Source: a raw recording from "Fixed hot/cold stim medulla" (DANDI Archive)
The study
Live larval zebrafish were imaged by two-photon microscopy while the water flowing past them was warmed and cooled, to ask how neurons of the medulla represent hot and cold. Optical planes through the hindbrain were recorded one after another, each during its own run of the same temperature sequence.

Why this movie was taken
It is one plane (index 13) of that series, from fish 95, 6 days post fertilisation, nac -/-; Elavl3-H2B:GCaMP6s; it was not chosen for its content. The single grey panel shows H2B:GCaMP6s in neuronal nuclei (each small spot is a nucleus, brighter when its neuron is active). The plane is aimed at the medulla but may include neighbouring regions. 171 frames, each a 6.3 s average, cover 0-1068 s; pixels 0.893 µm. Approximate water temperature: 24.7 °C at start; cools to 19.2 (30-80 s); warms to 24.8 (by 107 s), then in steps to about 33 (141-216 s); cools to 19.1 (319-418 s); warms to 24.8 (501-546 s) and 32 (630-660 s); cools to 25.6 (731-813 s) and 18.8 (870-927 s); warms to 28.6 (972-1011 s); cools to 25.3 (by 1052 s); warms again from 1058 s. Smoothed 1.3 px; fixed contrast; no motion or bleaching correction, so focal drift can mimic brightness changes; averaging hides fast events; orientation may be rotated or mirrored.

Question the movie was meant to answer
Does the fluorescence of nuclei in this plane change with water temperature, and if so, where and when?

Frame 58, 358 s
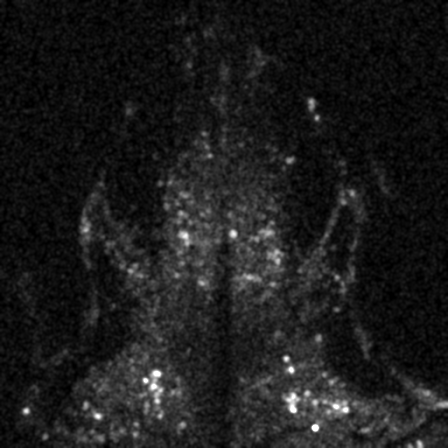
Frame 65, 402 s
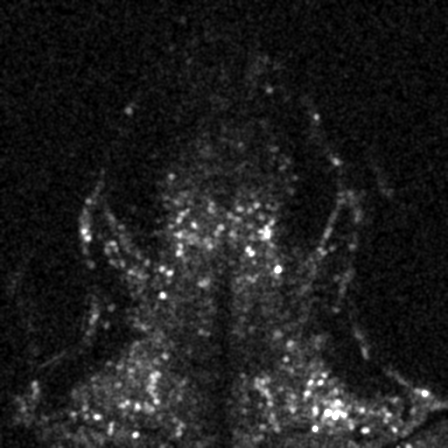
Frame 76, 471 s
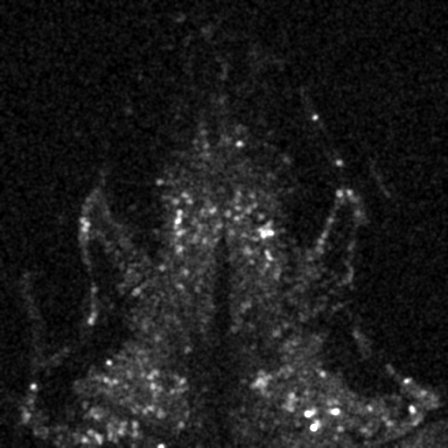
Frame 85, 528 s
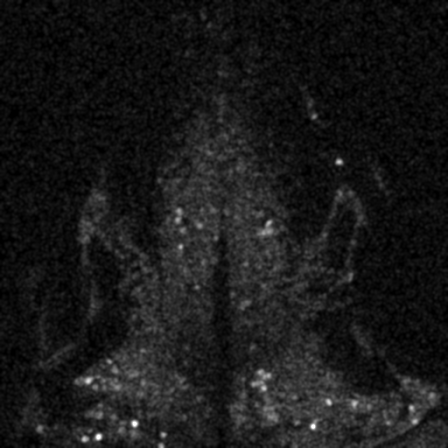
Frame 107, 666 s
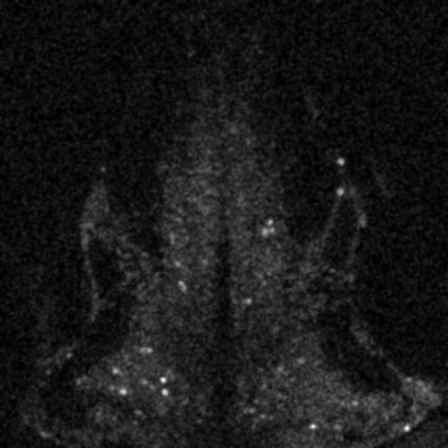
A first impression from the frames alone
Cooling from heat and cooling from 25 °C may recruit different ensembles. Seen: the patterns at 358-364 s and 792 s, both during cooling from about 32 °C, look nearly alike. The same midline nucleus, the same nucleus beside the midline and similar broad-end groups are bright. The nucleus beside the midline also shows at 396-427 s and 823 s, but is not obvious at 75 or 911-930 s, when cooling began near 25 °C. The patterns at 75 and 930 s resemble each other instead. Inference: thermal history, or falling temperature in the warm range, could select a separate ensemble from the deep-cold one. The tissue outline also differs between the two cases, so depth could select the cells. The midline nucleus is also bright at 94 s, so it is less specific.

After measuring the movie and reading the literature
Cooling-history split mostly follows focus drift
Different nuclei light up when water is cooled from heat than when it is cooled from 25 °C, but the tissue slab in focus differs too and accounts for most of the difference in five of six movies, so a memory of earlier heat is not shown.

Cooling brightened nuclei in this larva's hindbrain, and the first reader saw two kinds of pattern, one when cooling began near 32 °C and one near 25 °C. The decisive test, following the same cells in depth, cannot be run on single planes; what follows separates what is seen from what is inferred.

Seen: the split is real. At the same 20-22.5 °C, the two coolings from 25 °C agree at rho 0.81, but agree with cooling from heat at only 0.40-0.44. Of 467 spots, 21 are active only in coolings from heat and 26 only in coolings from 25 °C. The raw split recurs in five of five other movies, all sharing one temperature order.

Seen: the four named nuclei I measured are not exclusive to cooling from heat. The midline nucleus is as bright at 94 s, before heat in this run, as at frames 60 and 127 (0.57, 0.59, 0.56). The diffuse spot beside the midline is dimmer, not absent, in coolings from 25 °C, though at matched 20-22 °C it does favour cooling from heat.

Inferred: focus is probably the main cause. Outlines change with the stimulus, and similar anatomical change is visible in plane 1. Outline similarity predicts nuclear similarity (0.87), still 0.91 with every detected spot removed. Adjusting for dim anatomy leaves a same-history advantage of 0.04 or less in five of six movies. At 20 °C this plane's 25 °C-coolings resemble plane 11's cold heat-cooling frames more than its own heat-cooling does (0.32 and 0.26 v 0.14), as a shifted slab predicts; positions of the 25 °C-only spots are active in plane 11 during heat-cooling (p = 0.003, one of four tests).

Against this: fish 90 keeps an advantage of 0.180, and there better-matched anatomy goes with slightly less similar nuclei. Outline width alone removes nothing (0.338 remains), and right-outline position about half (0.184). Plane 11 keeps 0.138 by spot-free outlines. The heat-cooling-only spots were not clearly recovered in plane 11 (p = 0.30). No cross-history pair in this plane has matched anatomy, so the adjustment extrapolates.

The reader's frames were also unmatched: about 27 °C against about 19 °C. Spots seen only in cooling from heat peak near 29 °C, which the other ramps never reach, so tuning to warm-range cooling could mimic history.

Averaging to 6.3 s cannot create the split by itself, but one uncorrected optical plane can: cells leaving the slab look silent. History selection is unproven, not excluded. The record makes no claim and no source paper was found. The nearest opened paper describes false signals from z-motion in mice; what remains here is a caution about temperature-linked drift.

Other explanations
1. Cells tuned to falling temperature in the warm range, without memory. For: the 21 heat-cooling-only spots peak at a median of about 29 °C and reach only about 0.03 on rewarming, a range the 25 °C-coolings never enter. Against: slab not constant; spots also average 0.14 in the heat hold. About 40% that some contribute (can coexist with drift).
2. Thermal history selects an ensemble at the same temperature. For: raw 0.81 v 0.40-0.44; residual 0.180 in f90; width-matched pairs 0.71 v 0.54. Against: near zero after dim-anatomy adjustment in 5 of 6 movies; in f95 plane 0 three same- and four cross-history anatomy-matched pairs give 0.49 v 0.56; named nuclei cross the groups. About 18%.
3. Noise, saturation or sideways shift. Against: midline and diffuse-spot peaks are 8-35 times noise; shift at most 2.3 px; 0-510 saturated pixels in sampled frames. Below 3%.
4. Bleaching or slow change over time. Against: the two 25 °C-coolings, 840 s apart, are the most alike cold pair. Below 5%.

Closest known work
Nearest opened: PMC7318612 (passages): z-motion of several microns changes two-photon intensity and needs an anatomical marker; same artefact class, in mouse synapses during locomotion. What differs here is drift tied to a temperature stimulus in larval zebrafish; that is a caution, not a biological novelty. PMC12151342 (passages): larval zebrafish behaviour on a 25-28 °C thermal plaid, Elavl3-H2B:GCaMP6s line; no comparison of cooling from different starts in the passages. PMC13171105 (passages): mouse cold-selective spinal neurons; no history ensembles in the passages. PMC10624821 (abstract in a check, not opened): fly thermosensory ON responses independent of absolute temperature.

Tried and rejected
PCA of outlines as one depth axis: traces a loop. Left outline and fissure as depth gauges: noisy. Right-outline x and width as sole gauges: predict nuclei less well (rho 0.76, 0.70) and leave 0.184 and 0.338. Plane 11 lookup, four tests: 21 heat-cooling-only spots p = 0.30 (25 °C-cooling) and 0.06 (heat-cooling); 26 25 °C-only spots p = 0.147 and 0.003; plane spacing unknown. Anatomy-overlap band: empty in f95 planes 13 and 11 by outline and in f90; 5 pairs per side in f89 by outline (0.70 v 0.64), 3 and 4 in f95 plane 0.

